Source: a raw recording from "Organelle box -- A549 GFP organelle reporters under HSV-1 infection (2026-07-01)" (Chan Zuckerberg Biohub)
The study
Live A549 human lung adenocarcinoma cells, each well carrying one GFP-tagged organelle marker, are left uninfected or given mCherry-tagged herpes simplex virus 1 (HSV-1) at MOI 3 and imaged on a spinning-disk confocal.

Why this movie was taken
It is one of 16 fields of infected well B2 with this marker; nine fields of uninfected well A2 are the control. The collection records several organelle markers with and without virus; this field was not chosen for what it shows. Top left: GFP-tagged H2BC21, a histone marking chromatin, as a maximum projection that may not span the whole cell depth. Top right: label-free phase, one plane. Bottom left: the virus's mCherry, which fills infected cells, one plane. Bottom right: Hoechst (DNA), one plane. There are 7 frames, at 0, 3, 6, 9, 12, 15 and 18 h after virus was added; 0.351 µm per pixel. Fluorescence is shown at gamma 0.7 with fixed contrast, and the brightest parts can saturate. Bleaching, drift and focus are uncorrected. Cells can move, divide or detach unseen between frames, and fields of one well may overlap.

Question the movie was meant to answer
Do the chromatin marker, DNA stain, cell shape and viral mCherry signal change over 18 h after virus addition, and if so when and in which cells?

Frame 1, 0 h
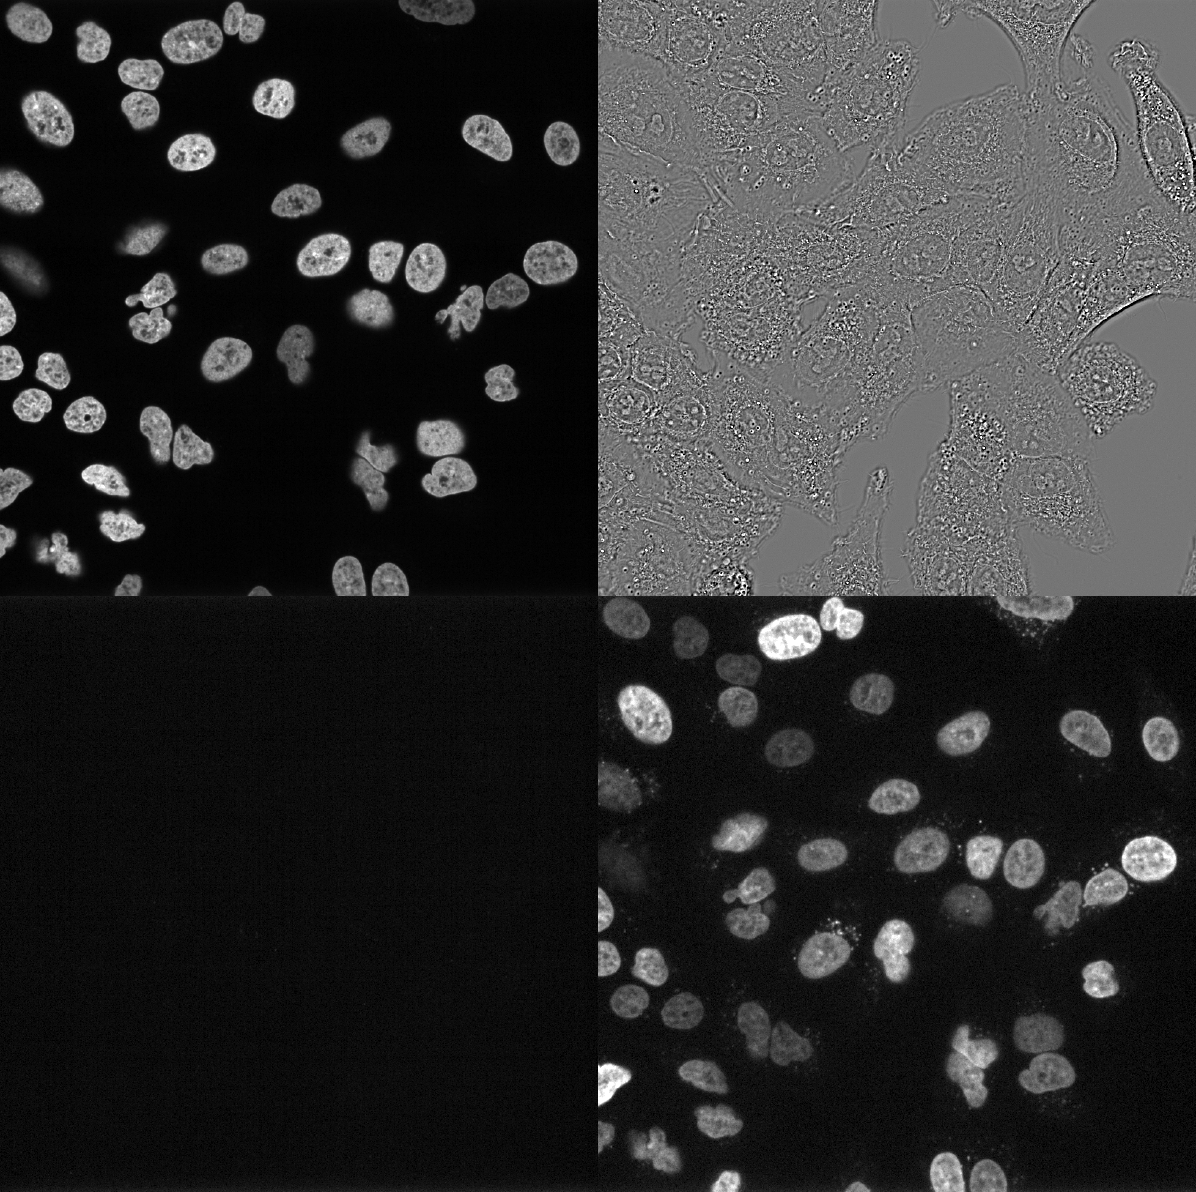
These A549 lung carcinoma cells package their DNA around histones, and GFP-H2BC21 reports that packaging while Hoechst reports the DNA itself. HSV-1 exploits this nucleus: in other work, its capsids dock at nuclear pores and release the genome, viral genes are expressed in a cascade, and replication compartments grow and push host chromatin toward the nuclear edge. Here viral mCherry should show which cells express the incoming genome. At MOI 3, random delivery would leave about 5% of cells without an infectious particle, though timing should still vary.

At 0 h the cells are in their starting state, with mCherry at background everywhere; virus may already be attached, but it has not made detectable reporter. Most nuclei are interphase, with H2B in a fine mesh, denser clumps and dark holes that are probably nucleoli. The cells are flat and spread in a patchy sheet with granular cytoplasm. Several nuclei are already lobed or fragmented, so irregular shape alone cannot later be credited to virus; it probably reflects faulty earlier divisions in this cancer line. Hoechst varies more between cells than H2B does, likely through dye uptake or efflux, DNA content and focal plane. Hoechst specks beside some nuclei may be dye trapped in vesicles.

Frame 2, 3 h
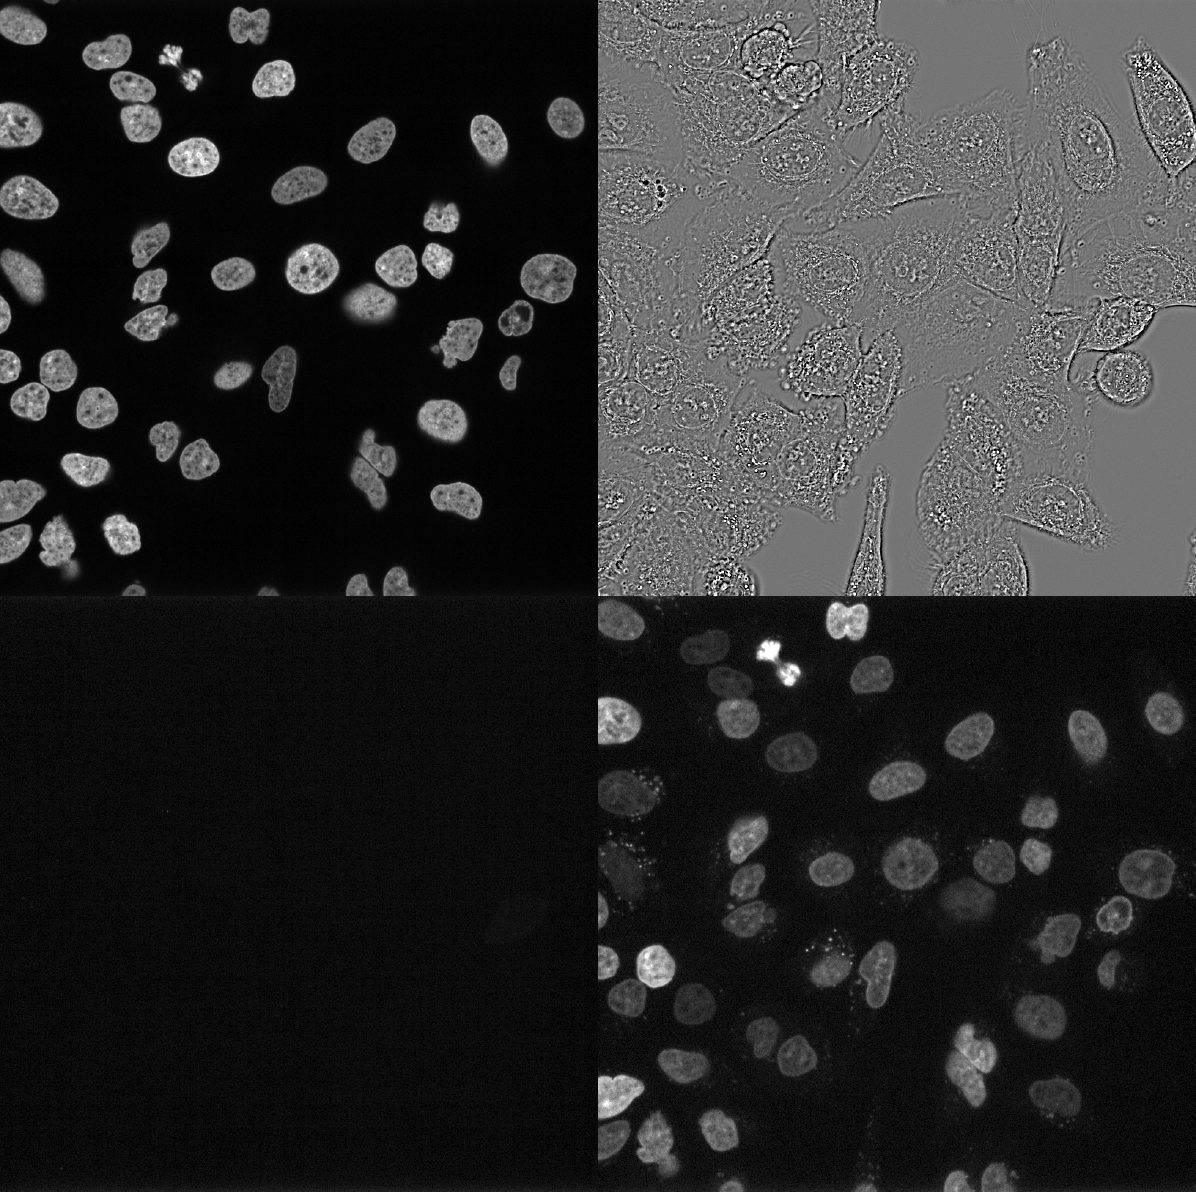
By 3 h the virus has probably begun expressing its genome in one cell: faint mCherry, just above background, fills a compact, drawn-in cell at the sheet's edge. Its nucleus, fairly even at 0 h if this is the same cell, now holds H2B and Hoechst in a bright rim around a darker interior. That fits a viral replication compartment displacing chromatin, although 3 h is early and one cell cannot prove cause. Its neighbour has rounded up around a small crescent nucleus without clear mCherry, so early infection or unrelated stress are both possible.

Elsewhere nuclei keep their mesh, but a few cells are already drawing in: a spread cell at the lower edge has narrowed to a spindle, and the sheet covers slightly less area, whereas uninfected cells spread further over these hours. One cell is finishing mitosis, with two condensed chromatin masses in rounding daughters; its parent was probably the large, Hoechst-bright nucleus nearby. A thin strand joining the masses suggests a chromatin bridge, supporting faulty division as a source of misshapen nuclei. Hoechst has dimmed by about 40% while H2B nearly holds; uninfected cells dim too, so dye loss or bleaching is likelier than DNA loss.

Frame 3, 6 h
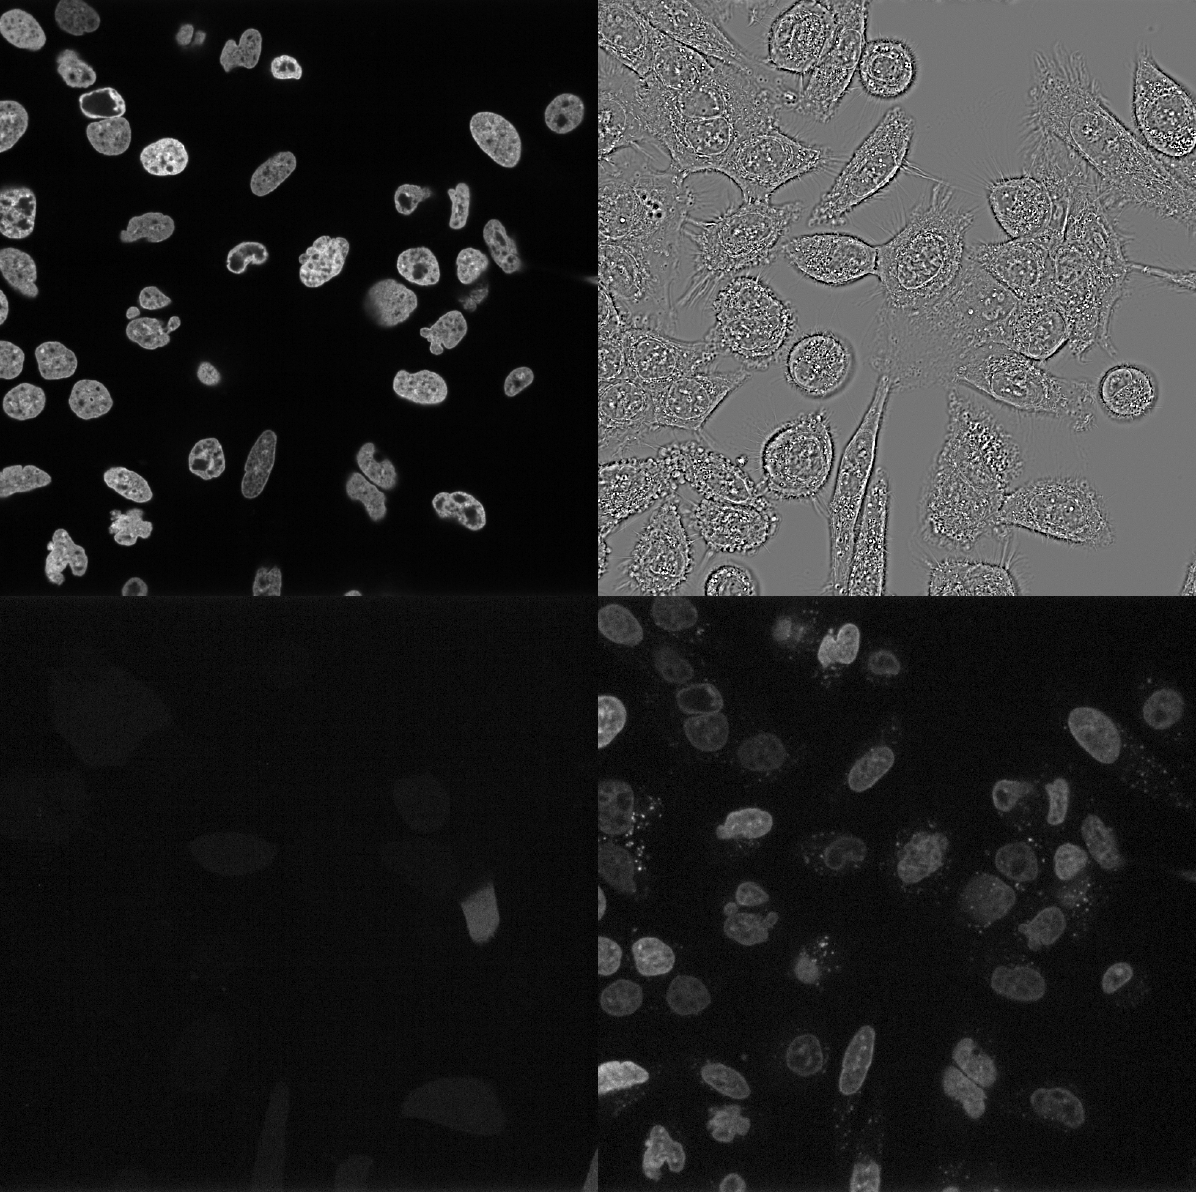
By 6 h infection has become widespread and asynchronous: viral mCherry is bright in one cell in the right-hand cluster, which may be the 3 h cell after migrating, and in another cut by the edge of the view, and faint in about eleven others. In the cluster cell H2B is now dim and ragged, though its nucleus may lie under a neighbour. In at least six of the faint cells, the nucleus has H2B-poor spaces larger than the usual nucleolar holes. Two nuclei, one oval and one crescent-shaped, are reduced to bright shells of H2B, and Hoechst repeats the rim. This matching strengthens the earlier interpretation that growing replication compartments displace host chromatin, although viral DNA itself is not labelled. Most mCherry-negative nuclei keep their mesh.

Many cells are also retracting, opening gaps and leaving thin fibres at their margins; several have rounded up. Uninfected cells spread and fill space over the same hours, so virus-driven loss of adhesion and cytoskeletal remodelling probably contribute, but some rounded cells lack clear mCherry, so reporter lag, division or stress remain possible. A few negative nuclei have become more lobed without cavities, a different change that cannot be assigned to virus.

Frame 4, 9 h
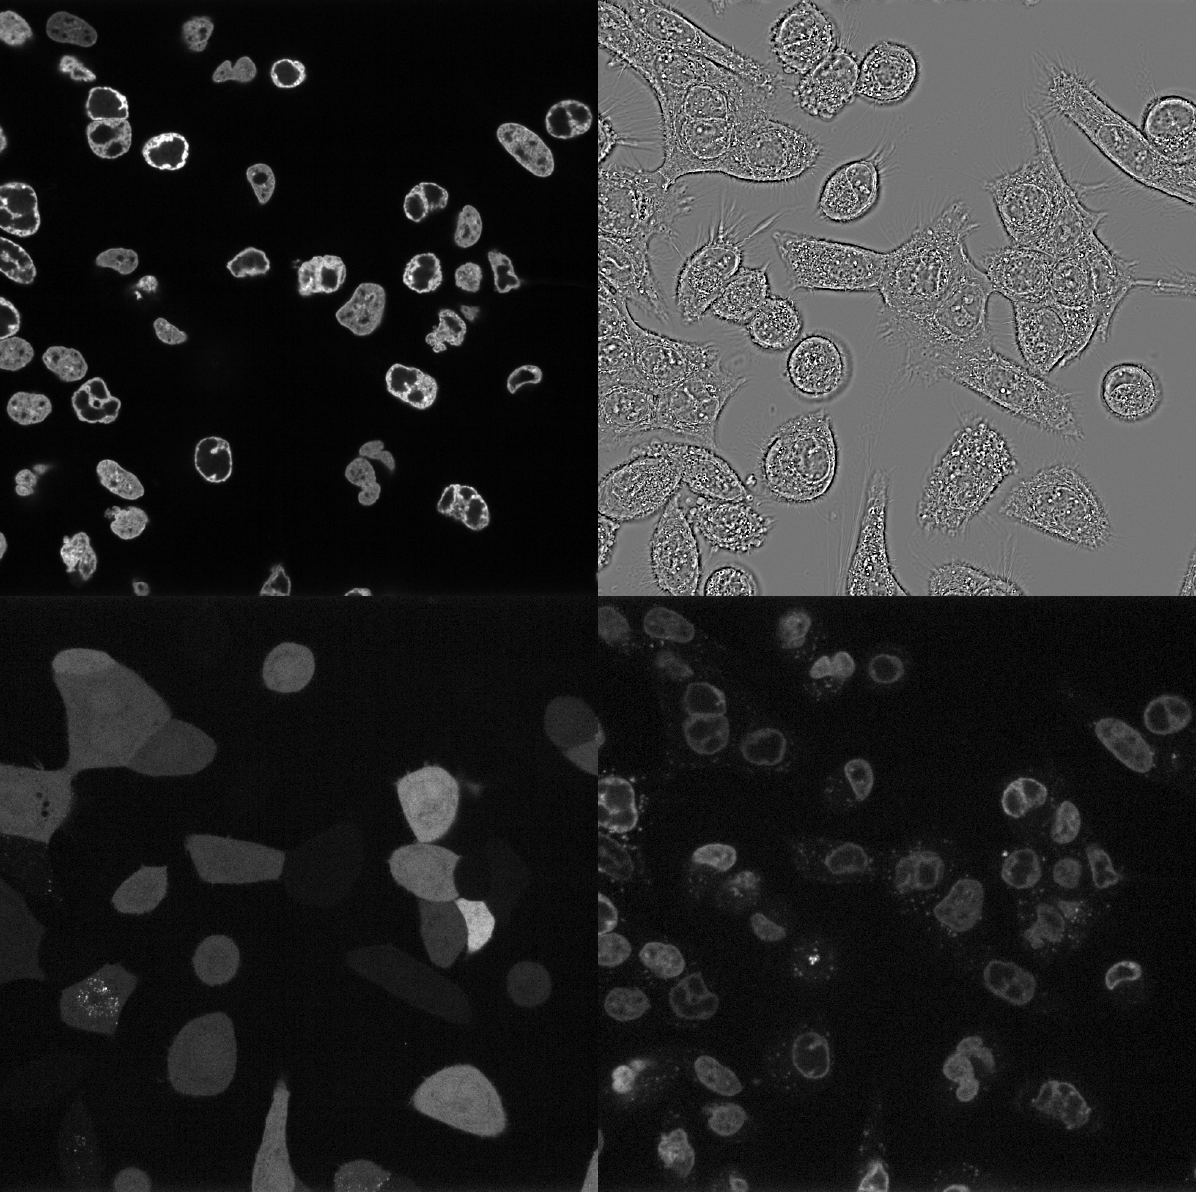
By 9 h most cells here are expressing virus, and the infection has moved from onset to extensive nuclear takeover: about half the nuclei are now largely hollow, against only a few at 6 h. Viral mCherry now clearly fills about twenty cells, at different levels even between touching neighbours, suggesting each started at its own time. In many of their nuclei H2B is reduced to a rim with thin bridges, and Hoechst matches it, as expected if replication compartments are enlarging and merging. One bright, meshed nucleus became a hollow shell in these three hours as its cell turned mCherry-positive. Some cells with very faint mCherry already have large cavities, so chromatin displacement can outpace visible reporter. In an apparently binucleate cell, the second nucleus has hollowed after the first.

Three cells that were rounded at 6 h, two with barely detectable mCherry and one with none, are now clearly positive, which favours an early effect of virus over unrelated stress for them. One has almost lost H2B signal, though its nucleus may lie outside the imaged depth. An elongated cell and a lobed nucleus remain without clear mCherry or cavities, so lobing still cannot be assigned to virus.

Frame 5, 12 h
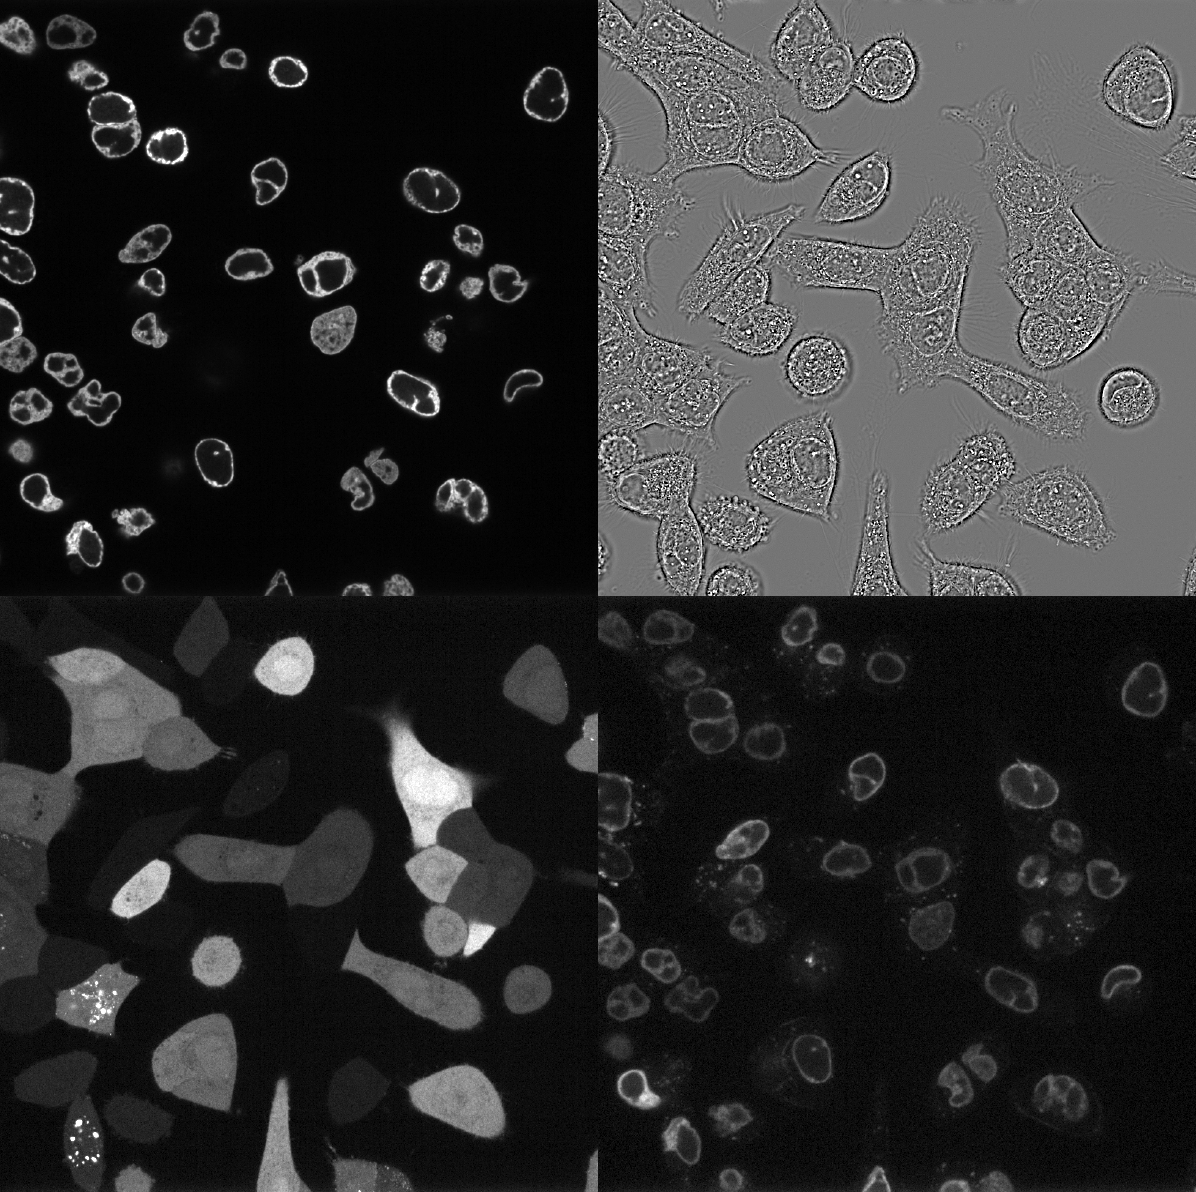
By 12 h the infection has reached almost every cell, and the early starters are moving into late nuclear remodelling. Viral mCherry has brightened in nearly all positive cells and now appears faintly in most others, so close to forty of the 43 visible nuclei lie in expressing cells. In the brightest cell of the right-hand cluster, several H2B-poor spaces have become one large cavity inside an expanded rim, which supports merging replication compartments. Its mCherry is over a third higher in the nucleus than around it, perhaps because small mCherry diffuses into the space chromatin vacated; other advanced cells show only about 15% excess, which an organelle-crowded cytoplasm could also explain.

Late starters follow the same path: a small meshed nucleus has hollowed while its cell's mCherry is only just detectable, so displacement again precedes clear reporter. The lobed nucleus left unassigned earlier now resolves into two, one in a faintly positive cell and the other in a cell still dark. One large nucleus beside the central cells keeps its mesh with almost no mCherry.

Two cells concentrate mCherry in growing puncta, probably lysosomes or autophagic vesicles, where mCherry resists degradation. Most cells remain attached, so chromatin collapse is not yet cell death.

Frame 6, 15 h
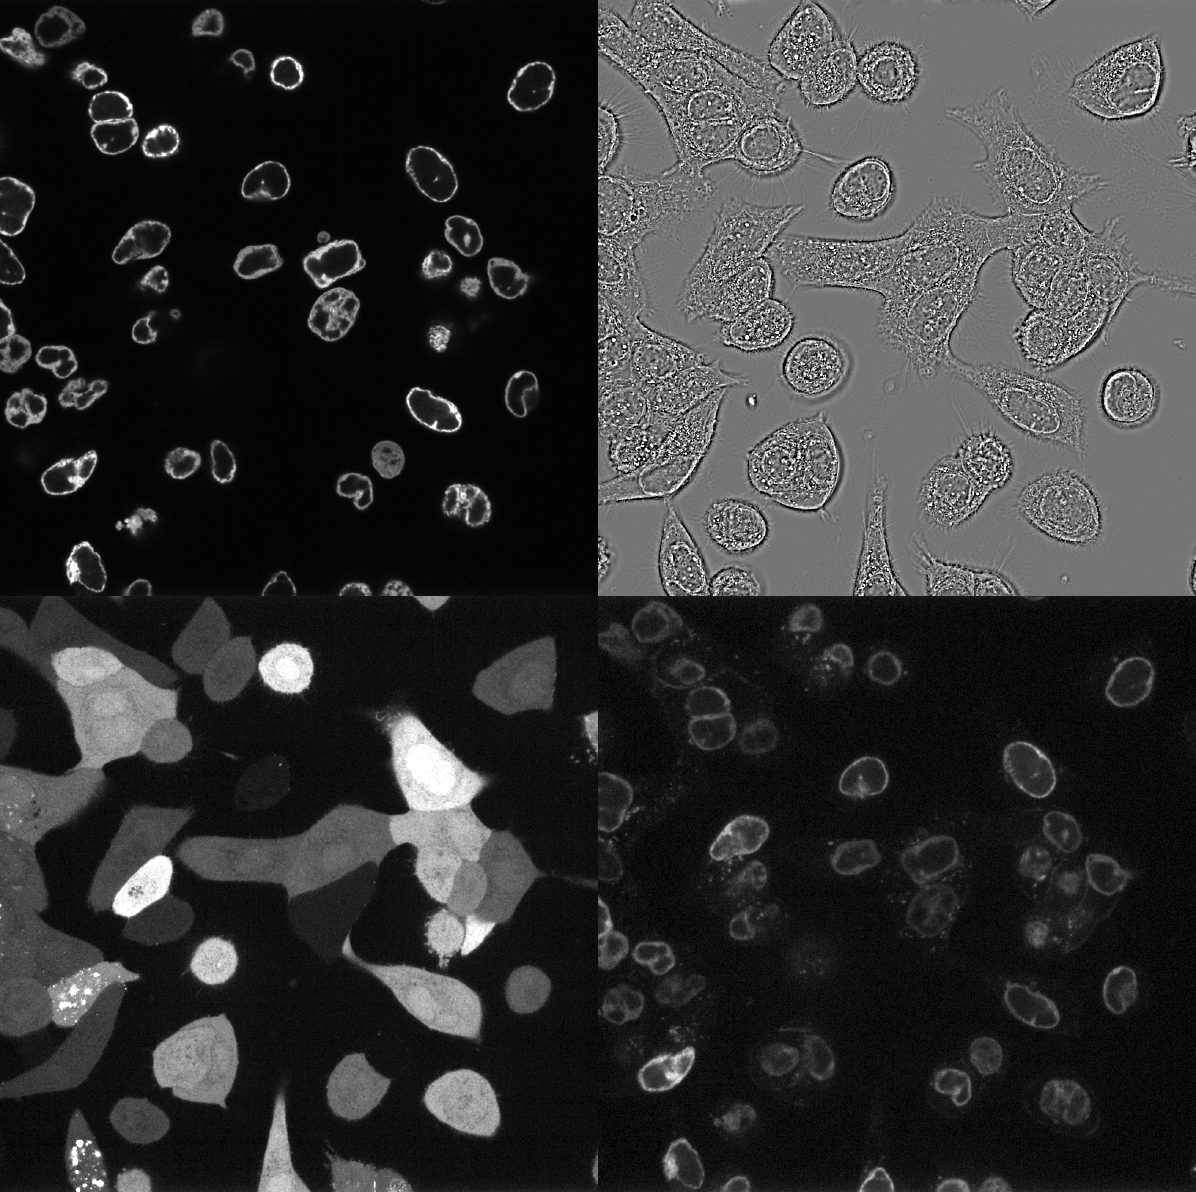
By 15 h the late starters are catching up. The large nucleus that kept its mesh beside the central cells now holds several H2B-poor compartments split by chromatin bridges, with a matching Hoechst pattern, although its cell's mCherry is still faint. In the right-hand cluster, one cell that was among the dimmer ones at 12 h has brightened more than sixfold. Another dim cell has a fully hollow nucleus and almost unchanged mCherry, so reporter level does not simply measure nuclear takeover. One rounded cell near the lower edge still lacks clear mCherry and keeps a mostly filled nucleus.

Nuclear enrichment of mCherry stays modest in advanced cells and is no stronger than at 12 h; the dim hollow cell shows none, so chromatin displacement alone does not set it. Several cells have rounded further, and one small cell in the right-hand cluster has a ragged, blebbing margin, perhaps early death.

The two touching central cells have swapped order: the one that was dimmer at 12 h is now slightly brighter, with a faint boundary still between them. Free mixing after fusion would equalise them, so independent expression fits better. The large lower mass now shows two nuclei and a step in mCherry, best read as two overlapping cells.

